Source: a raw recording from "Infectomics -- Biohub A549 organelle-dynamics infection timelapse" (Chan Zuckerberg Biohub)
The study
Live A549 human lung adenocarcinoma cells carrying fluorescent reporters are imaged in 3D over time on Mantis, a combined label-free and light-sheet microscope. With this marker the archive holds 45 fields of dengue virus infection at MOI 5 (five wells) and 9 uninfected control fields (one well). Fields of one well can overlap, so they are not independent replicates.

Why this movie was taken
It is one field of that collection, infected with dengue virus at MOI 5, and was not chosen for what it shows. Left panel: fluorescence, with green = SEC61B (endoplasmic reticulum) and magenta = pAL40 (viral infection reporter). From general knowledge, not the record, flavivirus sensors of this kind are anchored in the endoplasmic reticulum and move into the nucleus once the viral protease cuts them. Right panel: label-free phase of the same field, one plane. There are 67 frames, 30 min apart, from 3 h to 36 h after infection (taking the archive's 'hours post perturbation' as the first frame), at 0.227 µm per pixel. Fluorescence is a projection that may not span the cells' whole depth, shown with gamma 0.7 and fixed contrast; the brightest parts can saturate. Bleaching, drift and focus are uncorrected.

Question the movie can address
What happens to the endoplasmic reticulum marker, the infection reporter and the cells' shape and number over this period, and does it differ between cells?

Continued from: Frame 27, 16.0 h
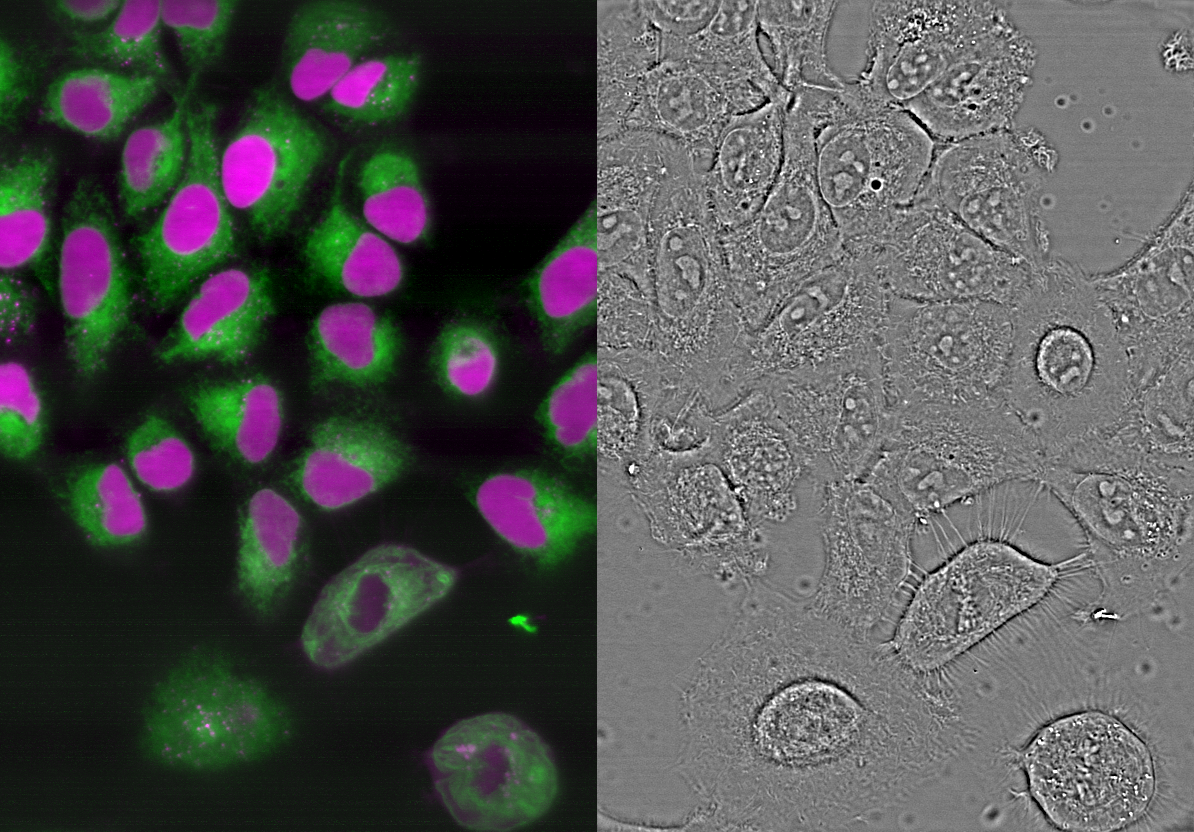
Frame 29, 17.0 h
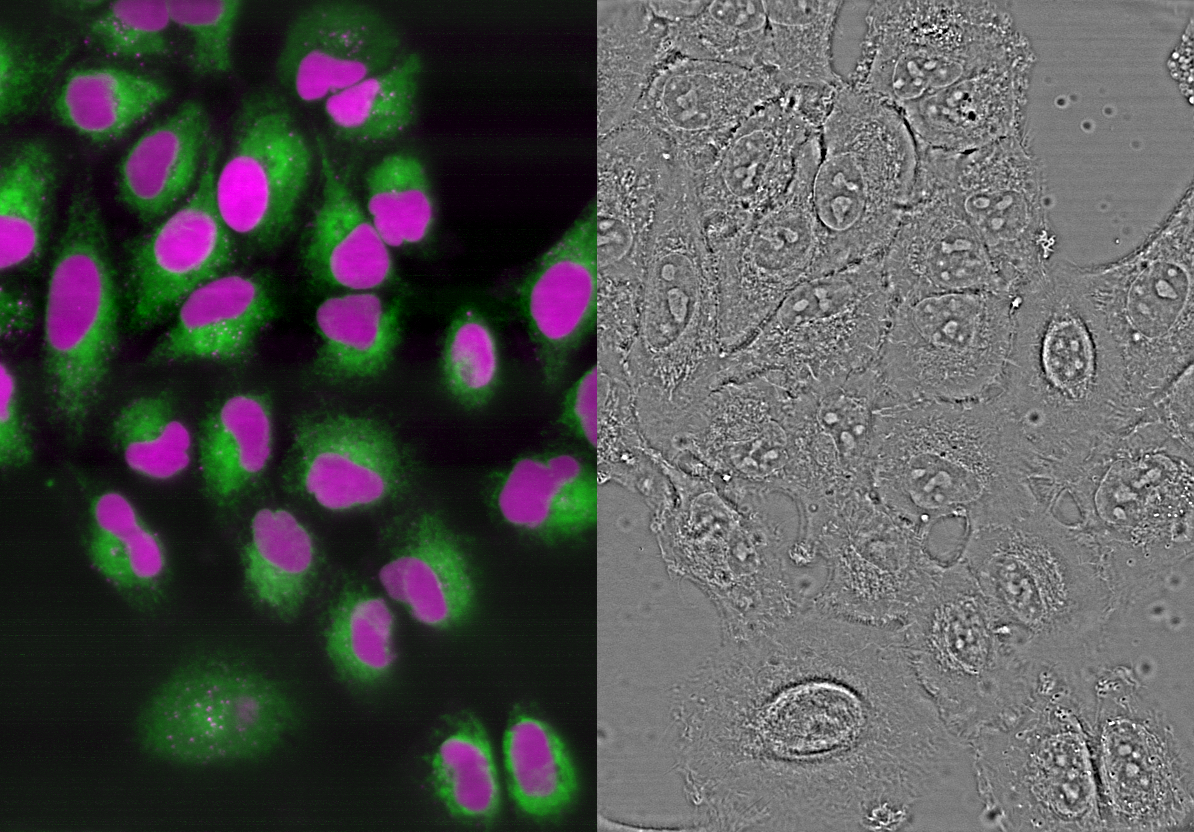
Both mitotic cells complete division, and their daughters show that much of their sensor was already free of the ER. The late neighbour has divided by 16.5 h, and its daughters already concentrate pAL40 in re-forming nuclei. The bottom-right cell's daughters are at an earlier stage, with small nuclei and hazy cytoplasm. By 17 h pAL40 fills their nuclei, leaving mainly SEC61B outside. Viral cleavage before division followed by re-import fits best, although the late neighbour's haze had suggested that cleavage was only starting. The right-hand compact cell does not divide; it elongates with clear nucleoli, so its rounding was not entry into mitosis.

The ER is now gathering beside many nuclei: SEC61B's densest perinuclear sector rises from about 1.8 to 2.3 times the median in an hour, while two uninfected fields of the same experiment stay near 1.4–1.5. Several nuclei indent beside dense SEC61B, and the two daughters from the 15.5 h division acquire kidney- and dumbbell-shaped nuclei. In Zika infection, a dense crescent of ER forms centrally (PMC7708840), but cytoskeletal forces after mitosis are also possible, because uninfected daughters have lobed nuclei too. The puncta-rich cell remains hard to read, its nucleus half hidden.

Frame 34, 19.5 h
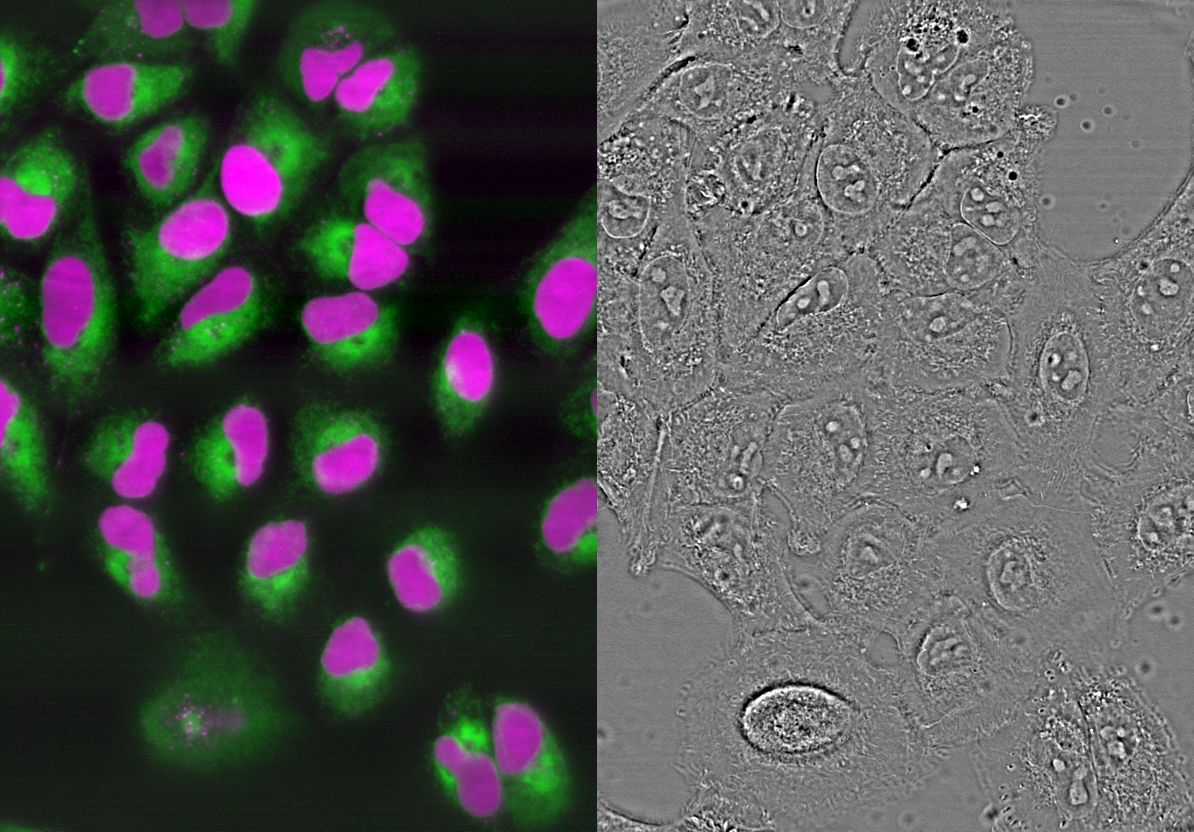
The infected cells are now reorganising the ER more than releasing sensor. SEC61B, already gathering at 17 h, concentrates further into a dense mass on one side of many nuclei, its densest sector reaching about 2.6 times the median by 18–19.5 h against about 1.5 in uninfected fields of the same experiment. Phase shows the cells still broadly spread, so the ER is probably being drawn inward rather than the whole cell shrinking. Several nuclei flatten or indent against these masses, and some masses surround a small SEC61B-poor spot, perhaps the centrosome–Golgi region. Flaviviruses concentrate ER beside the nucleus in other cells (PMC10754076), and in A549 cells West Nile and Zika replication vesicles cluster on one side at the microtubule-organising centre (PMC13288479). Replication sites are not labelled here, and stress could contribute.

pAL40 remains nuclear in most cells, and no new division is evident. One bottom-right daughter acquires a lobed nucleus without dividing again, so nuclear shape is still changing in interphase. The right-hand compact cell flattens and its nucleus brightens. The puncta-rich cell's puncta cluster centrally; its partly hidden nucleus looks brighter in pAL40 than the cytoplasm beside it, so it may be thick and weakly expressing rather than unreleased.

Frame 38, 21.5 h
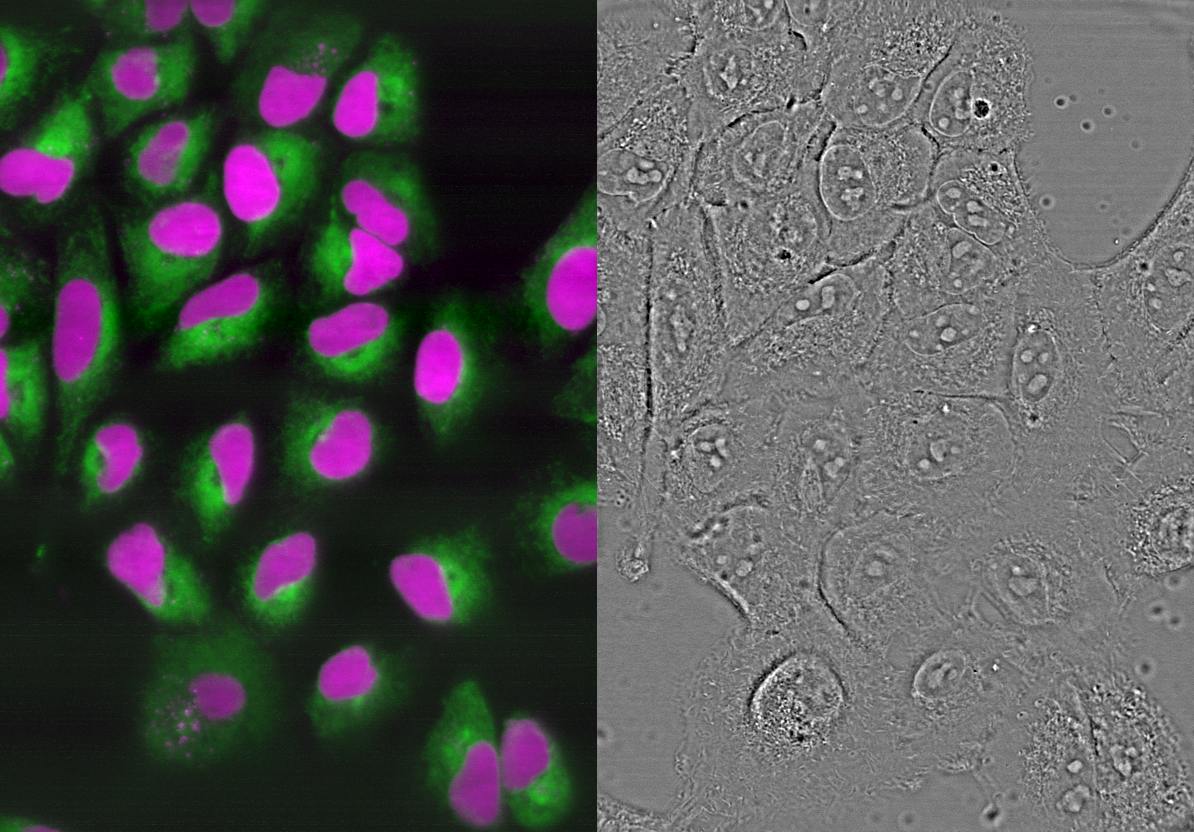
The infected cells are mostly holding their state rather than progressing: pAL40 stays nuclear, no cell visibly divides, and the ER masses persist without shrinking steadily. SEC61B remains packed beside many nuclei, often around the same SEC61B-poor spot, while in a few cells, including the left bottom-right daughter, it spreads out somewhat. That weakens a simple one-way ER collapse.

Nuclear shape is also reversible. The dumbbell nucleus and the bottom-right daughter's lobed nucleus become compact or elongated by about 20.5–21 h, whereas a neighbour's nucleus develops a deep notch around its ER mass. Shifting cytoskeletal or ER forces probably deform these nuclei.

The puncta-rich cell turns out to resemble the others. Its nuclear patch becomes a distinct oval as its puncta move to one side, and although the nucleus is dimmer than its neighbours', it holds about twelve times the pAL40 of its own cytoplasm at 20–21.5 h. Its sensor has therefore largely been released; weak expression and a thick central dome made this hard to see. At the right edge, one cell looks thicker and grainier, and its nuclear pAL40 dims; stress or approaching mitosis could explain this.

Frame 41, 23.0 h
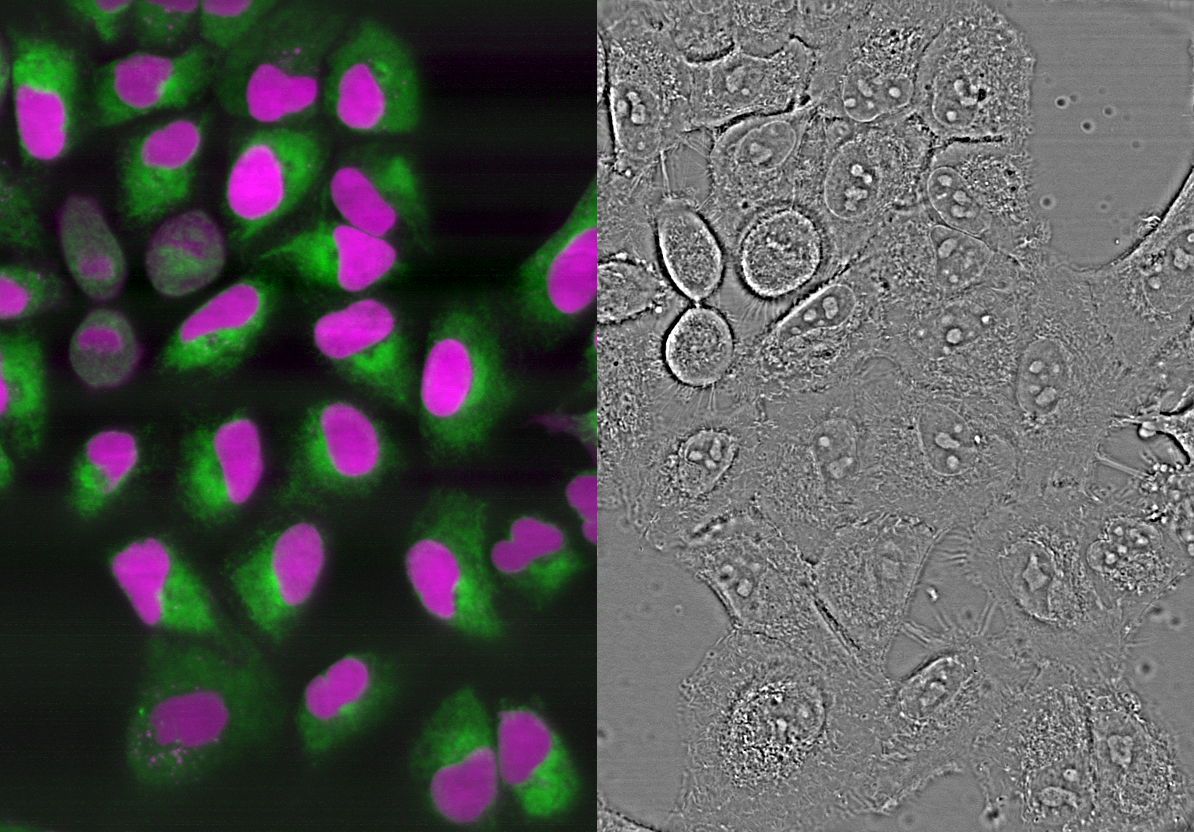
Infected cells resume dividing after a lull, so released sensor and a gathered ER still do not mark an exit from the cell cycle. The grainy right-edge cell was approaching mitosis: it is rounded by 22 h, with sensor at its periphery and SEC61B around a central clear zone. By 22.5 h a daughter has a pAL40-filled nucleus, which is deeply lobed by 23 h.

The elongated left cell follows. It loses its nuclear outline by 22.5 h and is two rounded daughters at 23 h, with pAL40 beginning to refill their nuclei. Its neighbour's nucleus leaks sensor into the cytoplasm at 22.5 h while still outlined, probably as the envelope becomes permeable, and the cell is round and mitotic by 23 h. Release from the nucleus dilutes the sensor, so dimming here need not mean loss.

The puncta-rich cell's dome flattens, exposing a larger nucleus with nucleoli. Its pAL40 stays at a similar brightness and about twelve times the cytoplasmic level as more of it comes into view, which favours better exposure of an already loaded nucleus over new entry. Elsewhere perinuclear ER masses persist.

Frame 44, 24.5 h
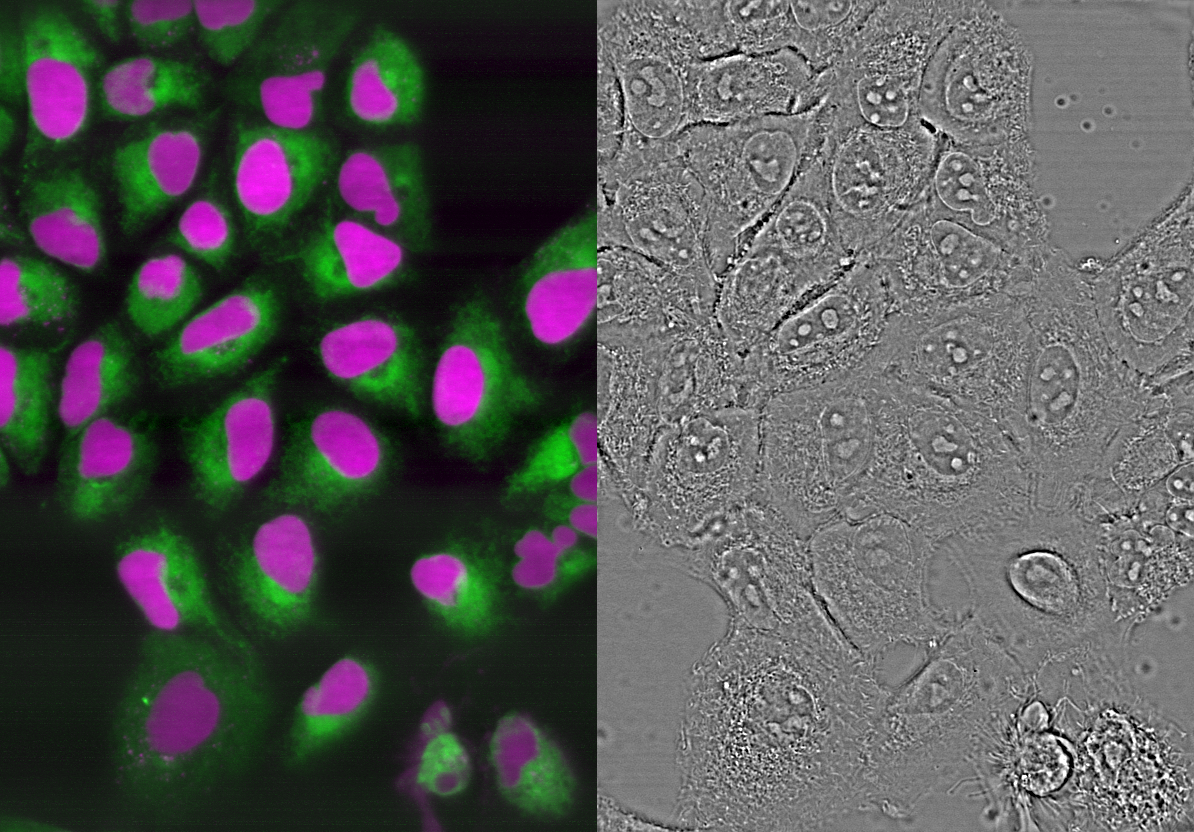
The first cells are now dying, probably by apoptosis, although no death marker is present. Both bottom-right daughters are spread with intact nuclei at 23.5 h. By 24 h the left one has collapsed onto retraction fibres, its SEC61B compacted and its pAL40 spilling into surrounding blebs. By 24.5 h its sister is also contracted and grainy, with a shrunken, dimmer nucleus. A new mitosis is unlikely only about 7 h after their last division. Their near-synchrony suggests inherited viral load or stress, or damage passed between neighbours; infection is a plausible cause but not proven.

Other infected cells complete division: the round mitotic cell yields two daughters by 23.5 h, and both recent pairs rebuild sensor-filled nuclei, though some daughters stay compact.

The cell above the dying pair thickens abruptly by 24 h, its nucleus and SEC61B contracting while a thin margin stays spread, perhaps an early stress response. Nearby at the right edge, a nucleus becomes multilobed. Elsewhere the ER remains perinuclear.

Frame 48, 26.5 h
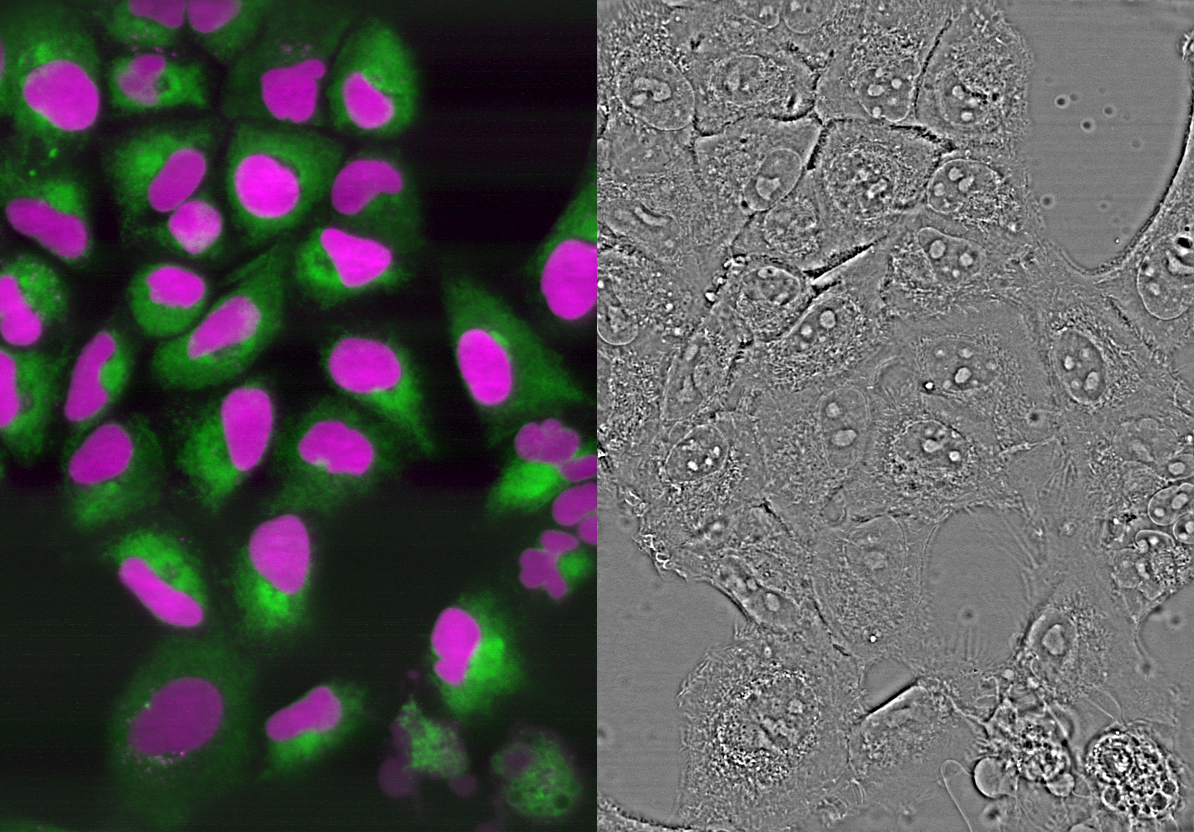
The two dying sisters now lose their internal organisation, while a stressed neighbour recovers, so death here is not yet spreading. The right sister rounds and fills with vacuoles by 25 h. Its nuclear pAL40 fades over the next hour or so, whereas membrane-bound SEC61B persists dimly between the vacuoles. That fits soluble, protease-cut sensor escaping through a failing nuclear envelope and plasma membrane, although quenching or degradation could contribute. The left sister shrivels, with weak pAL40 in detached-looking blebs. This vacuolated, leaky ending makes pure apoptosis less certain than I suggested; secondary necrosis or another lytic death is possible.

The cell above them, domed at 24.5 h, gradually flattens and moves toward the dying pair. Its nucleus enlarges and keeps its sensor, so its contraction was reversible and did not commit it to death.

No new division is evident. Interphase nuclei keep changing shape: the upper-right nucleus draws in its narrow lobe and is round by 25.5 h, then curves into a bean by 26 h, and a right-edge nucleus that was smooth at 26 h is lobed above a dense ER mass by 26.5 h. A central nucleus indents against its ER.

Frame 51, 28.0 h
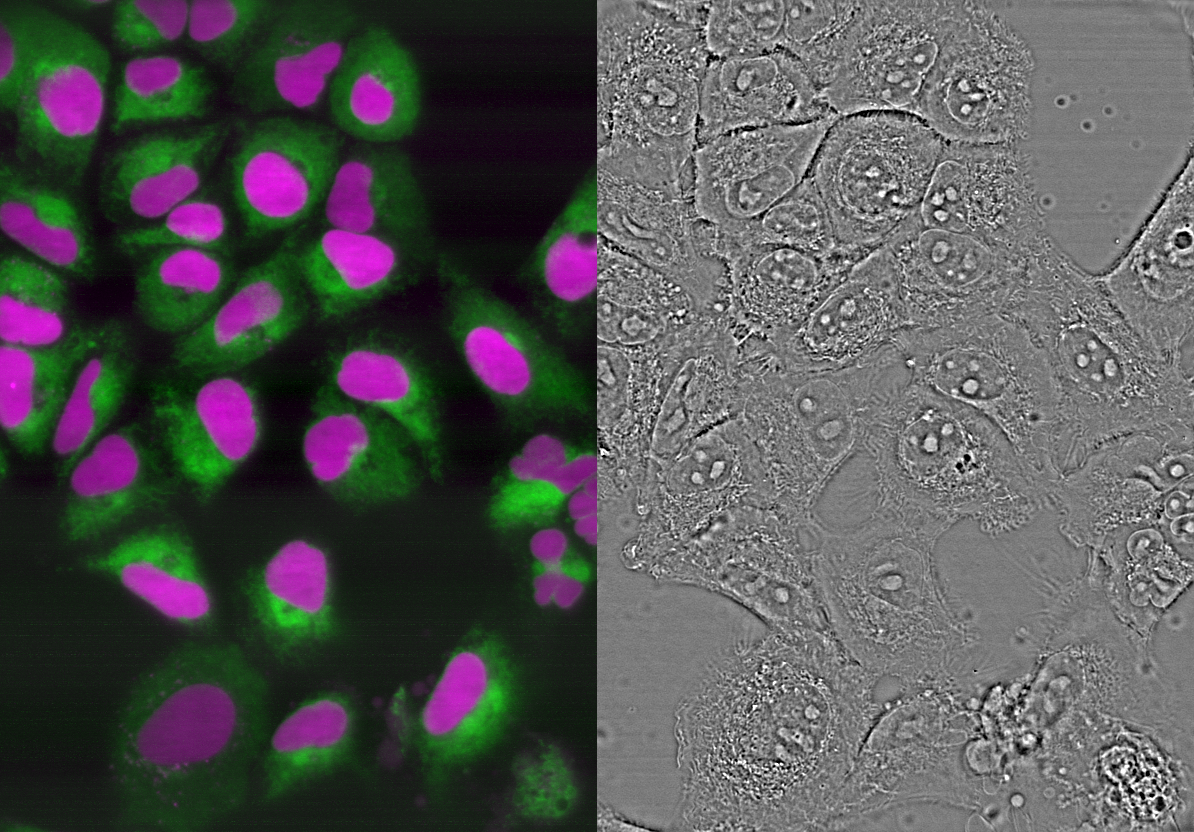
The surviving infected cells are mainly migrating and remodelling their nuclei, with no visible new division or death. In the central cell, the nuclear notch travels from the lower side to the right over 1.5 h, keeping a SEC61B-rich patch inside it, while the cell spreads a broad ruffled margin toward that side. The nucleus is probably rotating as the cell repolarises, with motors or the cytoskeleton coupling it to the gathered ER; this supports mechanical deformation over fixed damage. The cell that recovered from contraction loses its deep nuclear notch by 27 h and crawls against the left dying sister.

That sister's SEC61B and pAL40 fade to remnants by 28 h although its debris remains in phase, so reporter loss outpaces physical clearance. The right sister persists as a dim, vacuolated shell.

A right-edge multilobed nucleus draws out one lobe into a nearly separate sphere, without mitotic rounding. Elsewhere pAL40 stays nuclear. The puncta-rich cell's large nucleus is only about 60% as bright as the typical nucleus, but still about ten times its cytoplasm, so it has little sensor rather than unreleased sensor. Perinuclear ER masses persist.

